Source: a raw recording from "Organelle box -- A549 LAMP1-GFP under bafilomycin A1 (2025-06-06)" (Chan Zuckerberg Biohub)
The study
Live, uninfected A549 human lung adenocarcinoma cells, endogenously GFP-tagged at LAMP1 (a lysosome marker), were given bafilomycin A1 (5 or 50 nM), which blocks lysosomal acidification, or vehicle (DMSO), and imaged four times on a spinning-disk confocal, starting about 3 h or 20 h after treatment. Nine fields were filmed per condition; fields of one well may overlap and are not independent replicates.

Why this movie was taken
It is one field of the vehicle control, DMSO given 20 h before the first frame, for comparison with the drug-treated wells. Top left: LAMP1-GFP, the archive's maximum projection, which may not span the cells' whole depth. Top right: brightfield, one plane. Bottom left: nuclear stain. Bottom right: merge, GFP green, nuclei magenta. 0.349 µm per pixel. Only 4 frames, at 20, 21.65, 22.65 and 23.65 h after treatment, so cells can move, divide or detach unseen between frames. Fluorescence is reduced in size, with fixed contrast and gamma 0.7; the brightest parts can saturate. No correction for bleaching, drift or focus was added. The field was not chosen for what it shows and may be uneventful.

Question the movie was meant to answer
How do the LAMP1-GFP signal, the nuclei and the cells look in vehicle-treated cells, and does anything change across the four time points?

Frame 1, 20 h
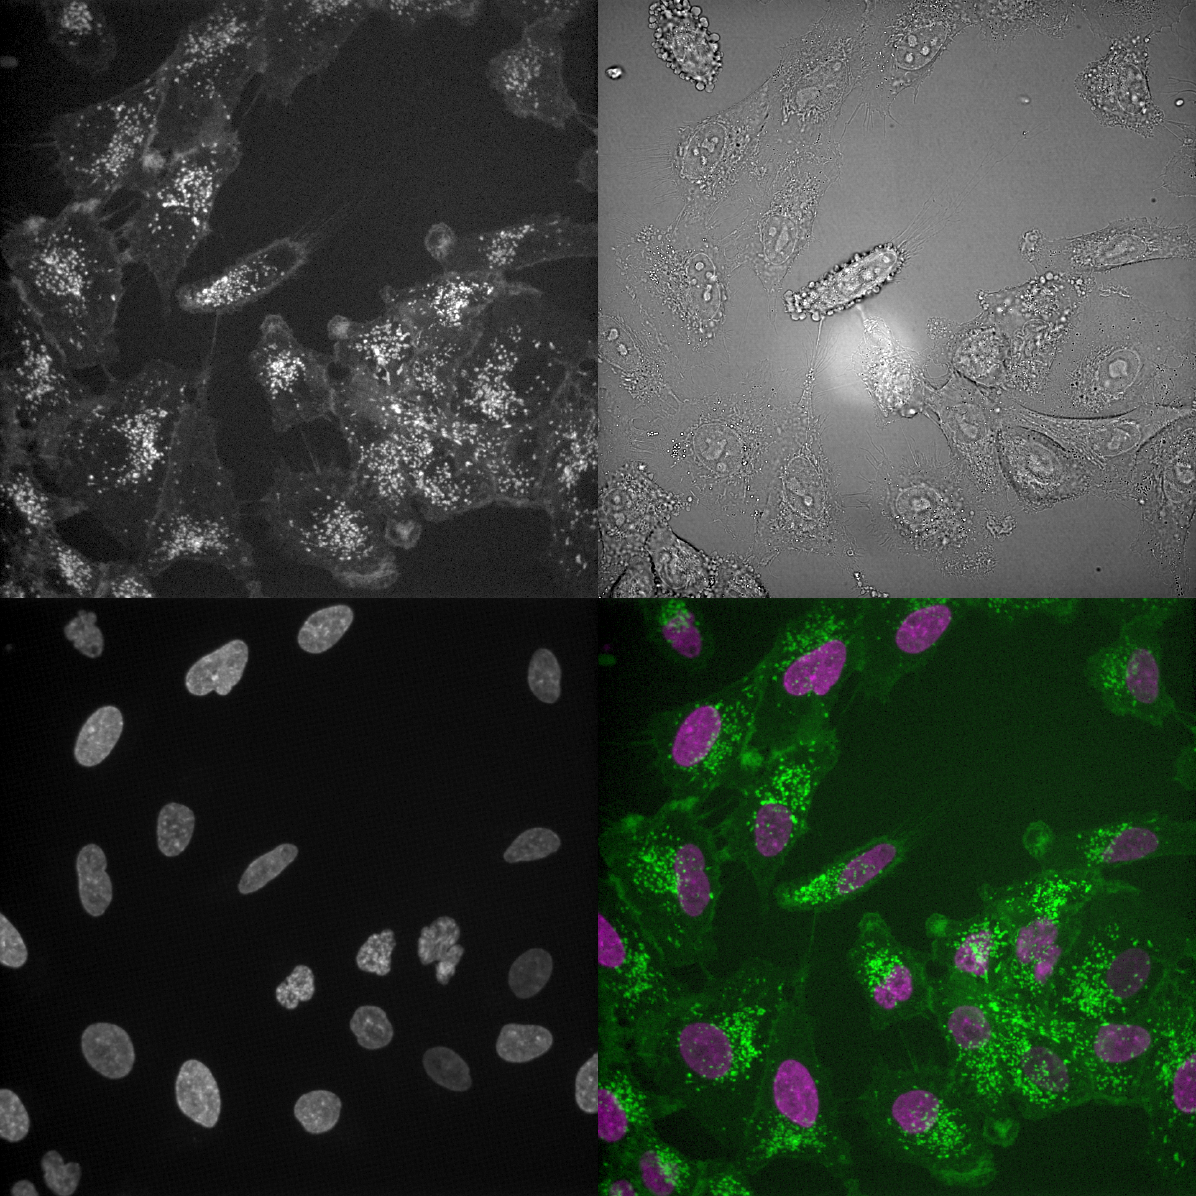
These A549 cells are sorting and digesting cargo through late endosomes and lysosomes, whose limiting membranes carry the heavily glycosylated protein LAMP1. Normally a V-ATPase pumps protons into these organelles to activate their hydrolases, while microtubule motors move them between the nuclear region and the periphery. Bafilomycin blocks that pump. These cells received only DMSO, so they show the baseline; LAMP1-GFP reports where the compartments are and how abundant they are, not their pH.

At 20 h, most cells hold many small, separate LAMP1 puncta, densest beside the nucleus and often to one side of it, with fewer toward the edges. That fits an organelle pool held near the microtubule-organizing centre, probably by dynein. Fainter LAMP1 outlines cell margins and thin protrusions, consistent with some protein at the plasma membrane.

The cells are attached and subconfluent, mostly with smooth oval nuclei and visible nucleoli, but they are not uniform. Three neighbouring nuclei are lobed with coarsely clumped chromatin, possibly from faulty mitotic exit or early damage; one frame cannot separate these. A narrow cell in the open space and another at the field edge are studded with blebs, suggesting contraction or stress, though the narrow cell keeps an intact nucleus and distinct puncta. Vehicle therefore does not mean every cell is healthy.

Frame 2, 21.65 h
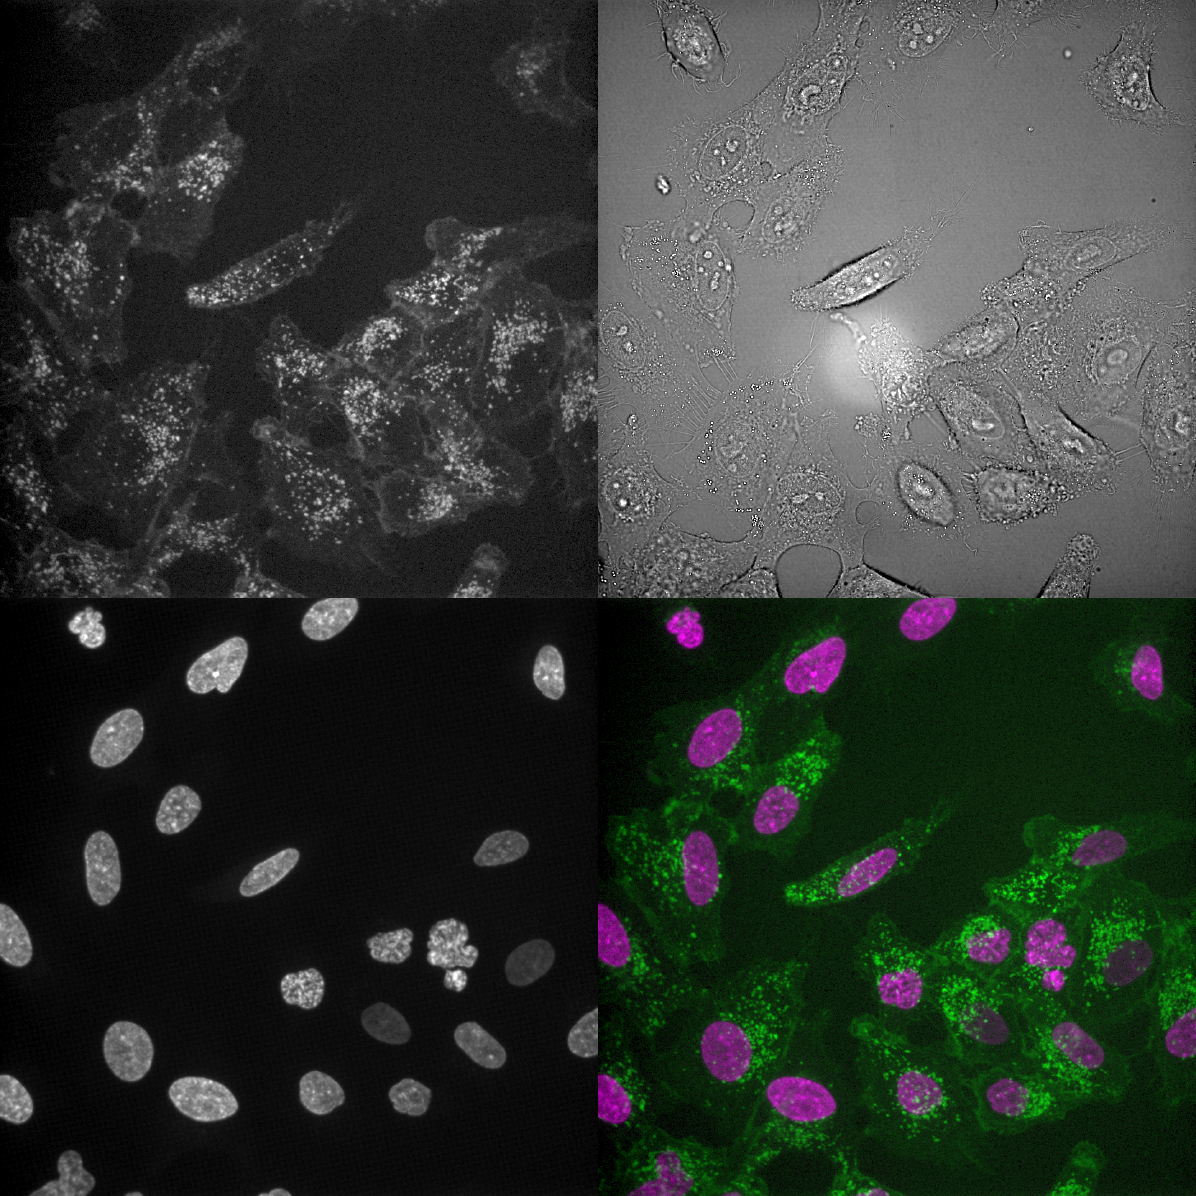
The two stressed-looking cells regained smooth surfaces, so their blebbing was reversible over this interval. Bleb-studded cells in neighbouring vehicle fields smoothed over the same interval, suggesting a shared, passing disturbance at the start, perhaps handling or dye addition. The narrow cell stayed in place, kept its nucleus and filled the zone of its thin fibres with a broader protrusion. Its LAMP1 puncta, previously held toward one end, now also reach into that protrusion, probably carried by motors as the cell respread. The cell at the field edge is smoother too, but its lobed nucleus, unchanged in area, stains over twice as brightly and looks more clumped, so surface recovery does not mean a healthy nucleus.

The three neighbouring lobed nuclei persist without shrinking, and their cells stay attached with LAMP1 puncta. One now has a separate-looking small nuclear body beside it. This favours a long-lived nuclear abnormality, perhaps from an earlier faulty mitosis, over rapid apoptosis, though slow damage remains possible.

In the crowded group, a pale and a brighter nucleus probably exchanged places as their cells migrated, and a nearby cell drew up into a smooth dome over its nucleus. LAMP1 stays punctate and largely perinuclear. Its brightest puncta fell to about 80% of their starting brightness while staying equally sharp, which fits bleaching better than defocus. Around four cells along the upper edge the signal fell further, to about a third to a half, so those cells may have received more light or be losing LAMP1.

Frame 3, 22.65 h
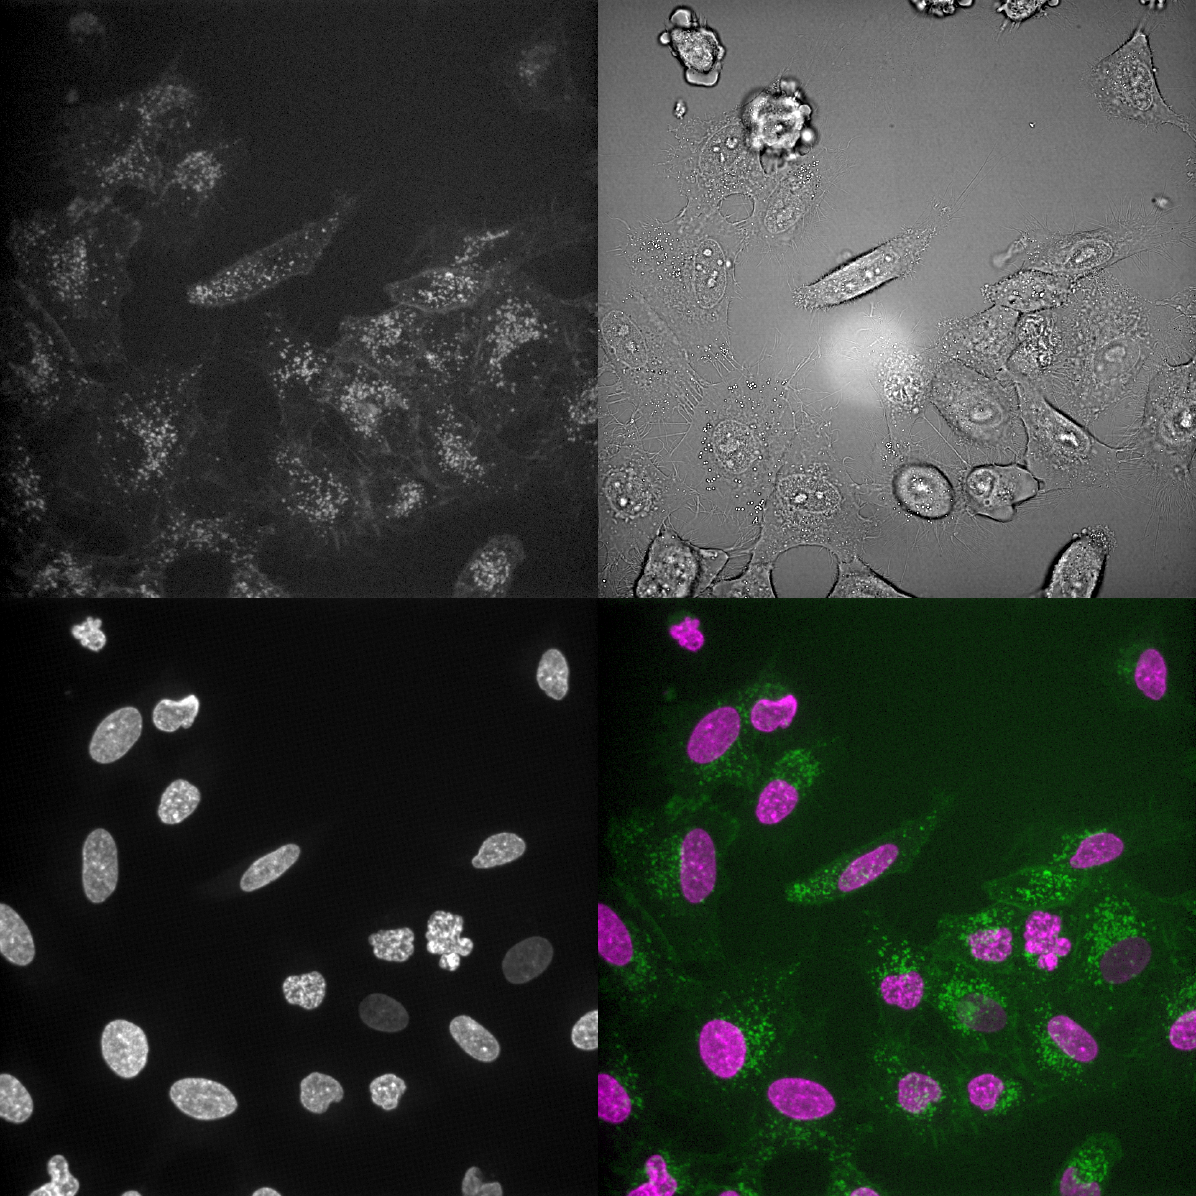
Cells along the upper edge are now contracting, so blebbing is spreading. In the upper-left group, the cell with the notched nucleus has rounded up under a coat of blebs, probably because actomyosin squeezes cytoplasm out where the membrane detaches from the cortex; in apoptosis, caspase-cleaved ROCK1 drives this contraction (PMC11139034). Its nucleus has shrunk by about a third, from roughly 345 to 224 µm², with chromatin packed brightly along one indented edge. That favours early apoptosis over mitotic rounding, though fragmentation is not visible and nothing here reports caspases. The lobed-nucleus cell blebs again with fewer, larger bulges around a smaller nucleus. The spread cell at the top margin has left its place, and blebbing, rounded cells now lie along that border. The narrow cell remains smooth.

Near the lower right, another cell has pulled in its margins and its chromatin stains brighter and more clumped, with little loss of nuclear area. The domed cell beside it is rounder, but its nucleus has not condensed. The three lobed nuclei persist, still without collapse.

LAMP1 stays punctate and mostly perinuclear, with its brightest puncta at about half their starting brightness but still sharp, while most nuclei stain brighter, probably from continued dye uptake. Bleaching is the likelier cause, so lysosome loss cannot be inferred. The cells now rounding at the upper edge lie where LAMP1 had already dimmed most, so light damage, perhaps helped by the dye, is a plausible cause.

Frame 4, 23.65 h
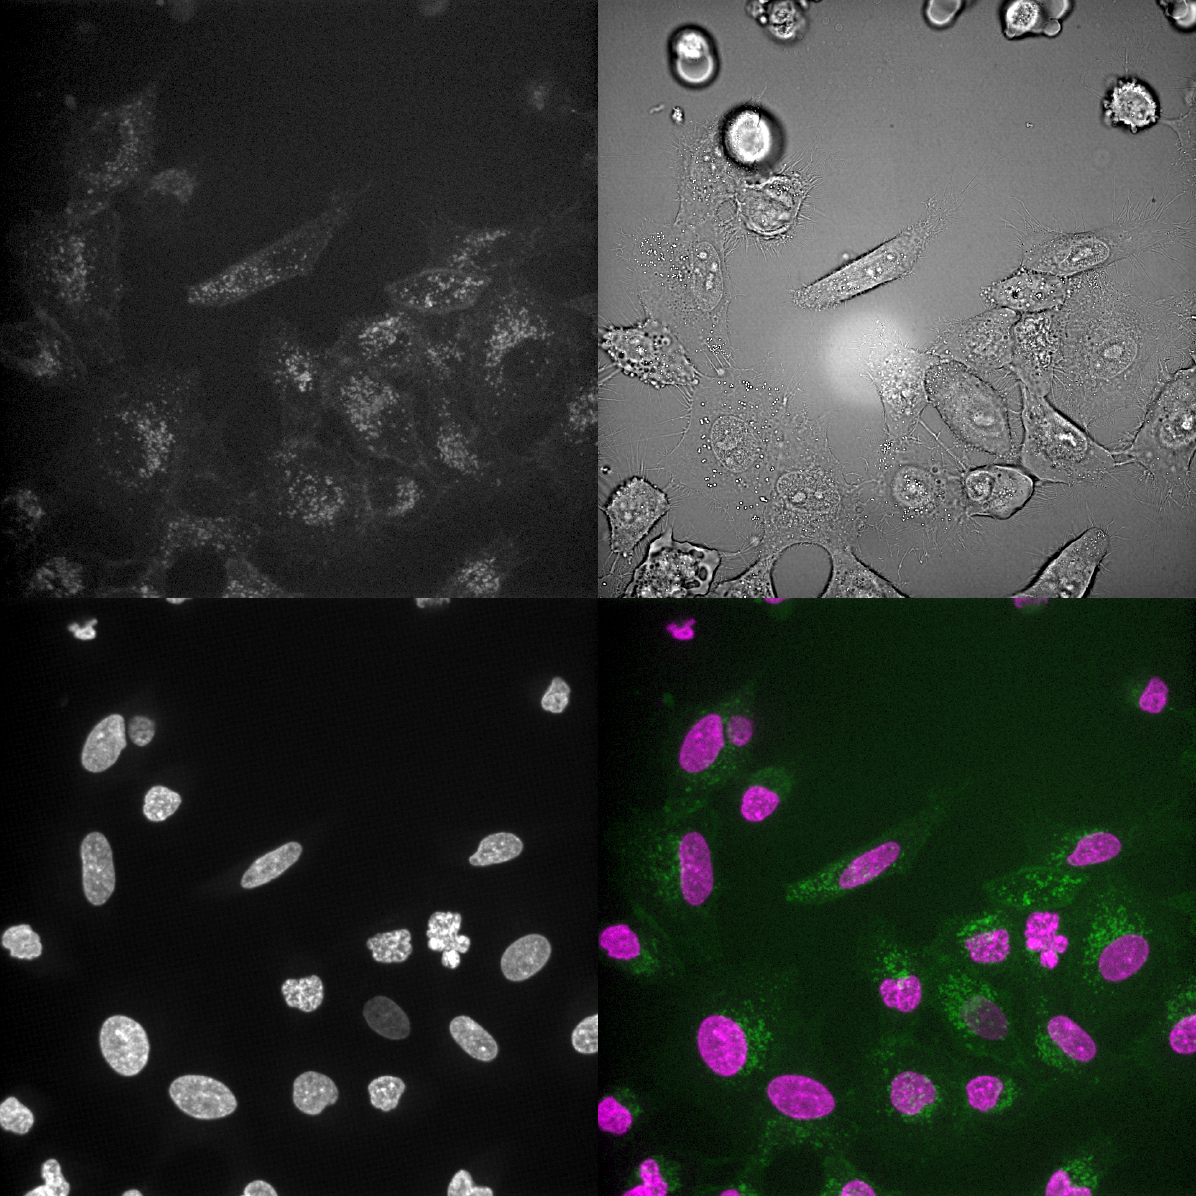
Contraction and detachment have spread to more cells. In the upper-left group, the formerly notched cell has become a smooth, refractile sphere with a small, round, dimmer nucleus, and the lobed-nucleus cell now pairs a compact granular body with one large, clear balloon of membrane. Their many small blebs have given way to swelling while the nuclei kept shrinking; the lobed one is less than half its 20 h area. This is probably advanced death with late, lytic swelling rather than recovery, though no marker of membrane rupture is present and lifting out of focus could also dim the stain. Cells along the top border are ballooning in the same way.

The previously spread cell at the upper right has rounded up under small blebs, its nucleus folded and reduced by about a third. Cells beside the upper-left group and along the left margin have also retracted, some leaving thin retraction fibres; their nuclei shrank too, and two left-margin cells contain vacuole-like spaces. The narrow cell and the lobed-nucleus group persist, while the domed cell at lower right has flattened, so rounding can reverse.

One pale nucleus at right brightened nearly threefold in place, without shrinking, while a neighbouring pale one barely changed. Changing dye uptake or efflux could explain this. LAMP1 remains punctate in attached cells, with its brightest puncta at about 40% of their starting level and still sharp, consistent with bleaching.

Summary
Late endosomes and lysosomes receive and digest cargo, while motors on microtubules set their position. LAMP1-GFP marks their membranes, not their acidity. At 20 h most of these DMSO-treated A549 cells were spread, with abundant LAMP1 puncta clustered near oval nuclei, but two cells were blebbing and several nuclei were lobed. By 21.65 h both blebbing cells had smoothed, and the narrow one had spread its puncta into a new protrusion. At 22.65 h the cell at the upper edge blebbed again, a neighbour with a notched nucleus rounded and blebbed as its chromatin condensed, and rounded cells replaced a spread one along the top border. By 23.65 h the first two were swollen and refractile with small nuclei, probably dying, and more cells at the upper and left margins had retracted. The narrow cell and the lobed-nucleus group stayed attached throughout. The brightest LAMP1 puncta fell to about 40% of their starting level while staying sharp, and most nuclei brightened, so focus loss is an unlikely explanation. Bleaching is the likeliest, but loss of LAMP1 is not excluded.

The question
The movie answers this partly. The 20 h frame best shows the baseline: discrete, mostly perinuclear LAMP1 puncta, faint surface signal, and mainly smooth nuclei in attached cells. Across the four frames, the punctate pattern persists in cells that stay spread, but its intensity falls clearly. From 22.65 h, contraction, blebbing and nuclear shrinkage appear in additional cells, most plainly at 23.65 h.

Other vehicle fields show this is not peculiar to one spot. In three more fields of the same well, two of which overlap, many cells rounded up over the same hours, more than here. A field given vehicle 3 h before imaging kept nearly all its cells attached, yet its puncta also fell to about 40%, as they did in one 50 nM bafilomycin field. Dimming is therefore not a drug effect and mostly reflects repeated imaging. Within this well, cells that rounded tended to be those whose LAMP1 had dimmed most by 21.65 h, including four along the upper edge here. That suggests light damage, but the link is only a correlation, and DMSO, dye or culture conditions remain possible. The later frames are a poor picture of unstressed cells, and drug-treated frames need time-matched vehicle controls.

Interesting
1. Blebbing had different outcomes. The narrow cell recovered and remained smooth, whereas the upper-edge cell smoothed, blebbed again and swelled. Cells may recover from contractile stress until a death program commits; I am confident of the shapes, not the mechanism. Minute-scale imaging with caspase-3/7 and membrane-integrity reporters, with ROCK inhibition and reduced-light or dye-free controls, would test this.

2. One pale nucleus at the right brightened nearly threefold between 22.65 and 23.65 h while another barely changed. Cells may differ in dye uptake or efflux. If the stain is Hoechst 33342, ABCG2 is a candidate, because blocking it raises Hoechst 33342 levels in A549 cells (PMC4633241). The brightening is clear; the cause is a guess. An ABCG2 inhibitor, or a fluorescent histone as an independent DNA reference, would test it.

3. Three neighbouring lobed, clumped nuclei lasted nearly four hours without their cells rounding up. A shared mitotic error is possible, but slow damage is too; my confidence in their origin is low. Lineage imaging with lamin and γH2AX staining could separate these.

